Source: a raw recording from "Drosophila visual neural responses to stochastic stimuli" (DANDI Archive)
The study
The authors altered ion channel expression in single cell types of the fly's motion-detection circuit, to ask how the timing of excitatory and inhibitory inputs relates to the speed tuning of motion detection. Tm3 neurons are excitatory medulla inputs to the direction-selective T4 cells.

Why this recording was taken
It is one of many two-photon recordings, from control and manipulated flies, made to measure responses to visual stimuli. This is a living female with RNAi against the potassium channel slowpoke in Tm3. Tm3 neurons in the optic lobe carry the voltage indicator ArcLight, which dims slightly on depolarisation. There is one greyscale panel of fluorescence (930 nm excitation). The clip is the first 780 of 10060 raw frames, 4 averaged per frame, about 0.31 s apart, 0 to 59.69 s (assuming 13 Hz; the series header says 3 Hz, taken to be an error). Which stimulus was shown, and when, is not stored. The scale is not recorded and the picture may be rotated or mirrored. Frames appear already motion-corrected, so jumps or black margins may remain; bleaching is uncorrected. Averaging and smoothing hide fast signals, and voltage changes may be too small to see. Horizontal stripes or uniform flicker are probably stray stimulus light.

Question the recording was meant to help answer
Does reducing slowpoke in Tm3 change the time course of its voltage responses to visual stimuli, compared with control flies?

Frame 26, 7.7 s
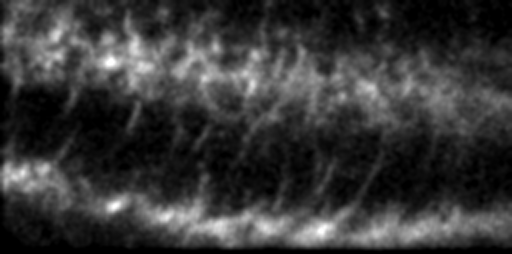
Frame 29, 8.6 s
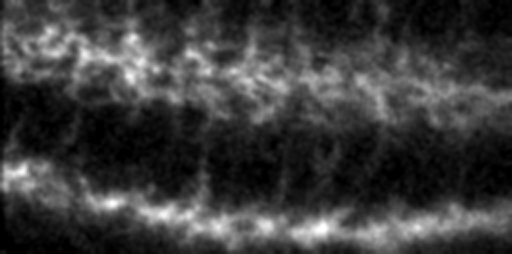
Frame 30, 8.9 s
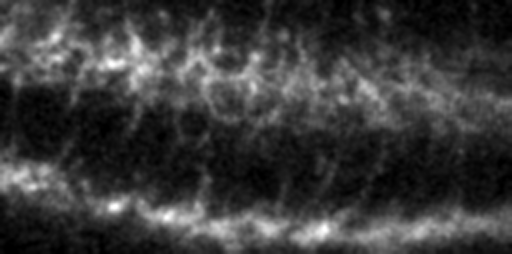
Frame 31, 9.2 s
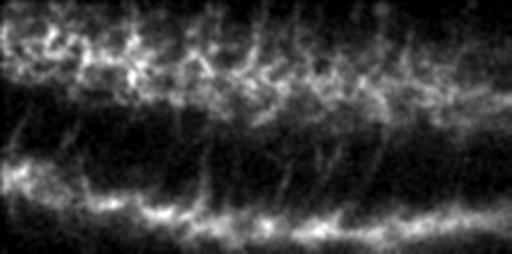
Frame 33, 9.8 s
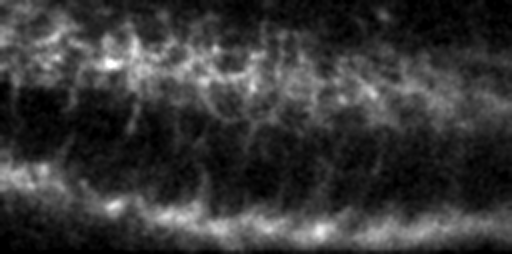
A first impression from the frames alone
Arbor and terminals dim in antiphase with the flickering background light. Seen: notes report that both layers dim by about 2% and 4% either side of the mean each time the background brightens, roughly every 0.8 s, and only during the flicker. Known: Tm3 depolarises to light and ArcLight dims on depolarisation, so the sign fits. Inference: this is a probable population voltage response in a slowpoke-knockdown fly. Added stray light alone has the wrong sign. Alternatives are a detector effect or stimulus light reversibly switching the fluorophore. With fewer than three frames per cycle, the period may be aliased and the waveform cannot be read.

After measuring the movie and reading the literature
Tm3 glow dims with each stimulus light flash
While stimulus light flickered, the fluorescent voltage reporter in this fly's Tm3 visual neurons dimmed as the light came on, probably because these light-responsive cells were excited, and the flicker was really twice a second rather than once every 0.8 seconds.

The tests that would settle the cause could not be run: no voltage-insensitive fluorophore, no control fly under this flicker, no unaveraged frames, no independent focus measure.

Tm3 cells carry ArcLight, which dims when the membrane depolarises. During the one flicker epoch of this slowpoke-RNAi fly, both Tm3 layers dim as stray stimulus light brightens the background. In 75 of 90 well-registered flicker frames each layer deviates opposite to the background, rising to 57 and 59 of 62 when the background deviates clearly, and returning to chance (35 and 28 of 61) afterwards. So the first reader saw something real, and 2% and 4% are right for the averaged frames.

The period is not right. Averaging 0.31 s per frame aliases anything faster than 1.6 Hz. Rows are scanned in sequence, so background phase must advance down the picture; it advances as 2 Hz predicts, not 1.25 Hz, in both flies with this stimulus. A simulation of the same pipeline returns the measured slope, and shows that averaging shrinks a 10% square dimming to 3.1%. The real dimming is therefore nearer 14-19% peak to peak. With unmodulated fluorescence the simulation gives brightening, so the processing alone did not make the antiphase.

What dims the cells is inferred. One global fall in detector gain should scale pixels alike, yet at the same rows and similar brightness the left arbor dims 3.6% and the right 5.9%. Tm3 membrane potential is known to follow luminance positively (PMC8891015). Depolarisation to each light phase is the best explanation, at about 65%.

Several measurements go against it or weaken it. Dimming here coincides with local light within about 10 ms, although vision takes tens of milliseconds; a transient response could offset this (inference). In the second fly dimming lags by 58-93 ms, so the flies disagree, and its sign count falls from 96 to 71 of 99 blocks as poorer frames are removed. The amplitude is large for graded potentials. Stray amplitude falls about 18% together with fluorescence, as detector gain loss would predict. A contrast index follows the flicker, so focus is not excluded. Detector, fluorophore-switching and focus effects remain alive.

Fluorescence also falls by about a quarter during flicker and partly recovers; cause unknown.

Both testable flies are slo RNAi; the other four movies lack this epoch. Nothing here speaks to slowpoke. The source paper could not be opened. A light-evoked Tm3 response is expected, so the interest is low.

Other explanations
1) Detector gain loss under stray light, about 0.13. For: near-zero lag; dimming roughly proportional to F (angle -1.9 deg) and stray amplitude falls about 18% alongside F. Against: unequal depth within the same rows; brighter blocks do not dim more in proportion; lag in the second fly. It could contribute to the slow fall.
2) Stimulus light directly switching the fluorophore, about 0.09. For: fast, in phase, in labelled tissue. Against: needs full recovery within 250 ms at projector light levels (inference); predicts no lag in the second fly. Untested.
3) Focus or tissue motion locked to the flicker, about 0.08. For: contrast index and correlation follow the flicker above null. Against: little in-plane shift, 98.7% of blocks share one sign.
4) Activity-linked pH change on the pHluorin, about 0.05 for the 2 Hz part, likelier for the slow fall. ArcLight uses super-ecliptic pHluorin.
5) Stray light, averaging or aliasing alone: excluded. Simulation with unmodulated fluorescence gives in-phase brightening, never antiphase.

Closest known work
Nearest paper opened: PMC8891015 (passages). Whole-cell recordings in vivo find Tm3 membrane potential positively correlated with luminance. Same: cell type and sign of response. Differs: electrodes, white noise and edges, no slowpoke knockdown, no ArcLight. What is left as new is only the optical form of that response in slo-RNAi flies at 2 Hz, with cause untested. PMC4242678 (passages opened): ArcLight is a super-ecliptic pHluorin probe whose fluorescence changes with voltage; no fly vision. PMC9474608 (source; could not be opened): by aim the closest match, unverified. PMC4243710, PMC5606228 and PMC3874294 (leads recalled from memory) were not available.

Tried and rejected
0.8 s as the true period (row phase). Stray light, averaging or aliasing alone (simulation). In-plane motion. Saturation. Harmonics at 4 and 6 Hz to read the waveform: near noise, so it cannot be recovered. Sharpness as a clean focus test: it follows the flicker but is confounded by the dimming. Control and cac movies as tests: no 2 Hz epoch. The bright diagonal line in rec_15982270 as an unlabelled control: identity unknown, motion too large. Difference in timing between layers: about 9 deg, not secure.

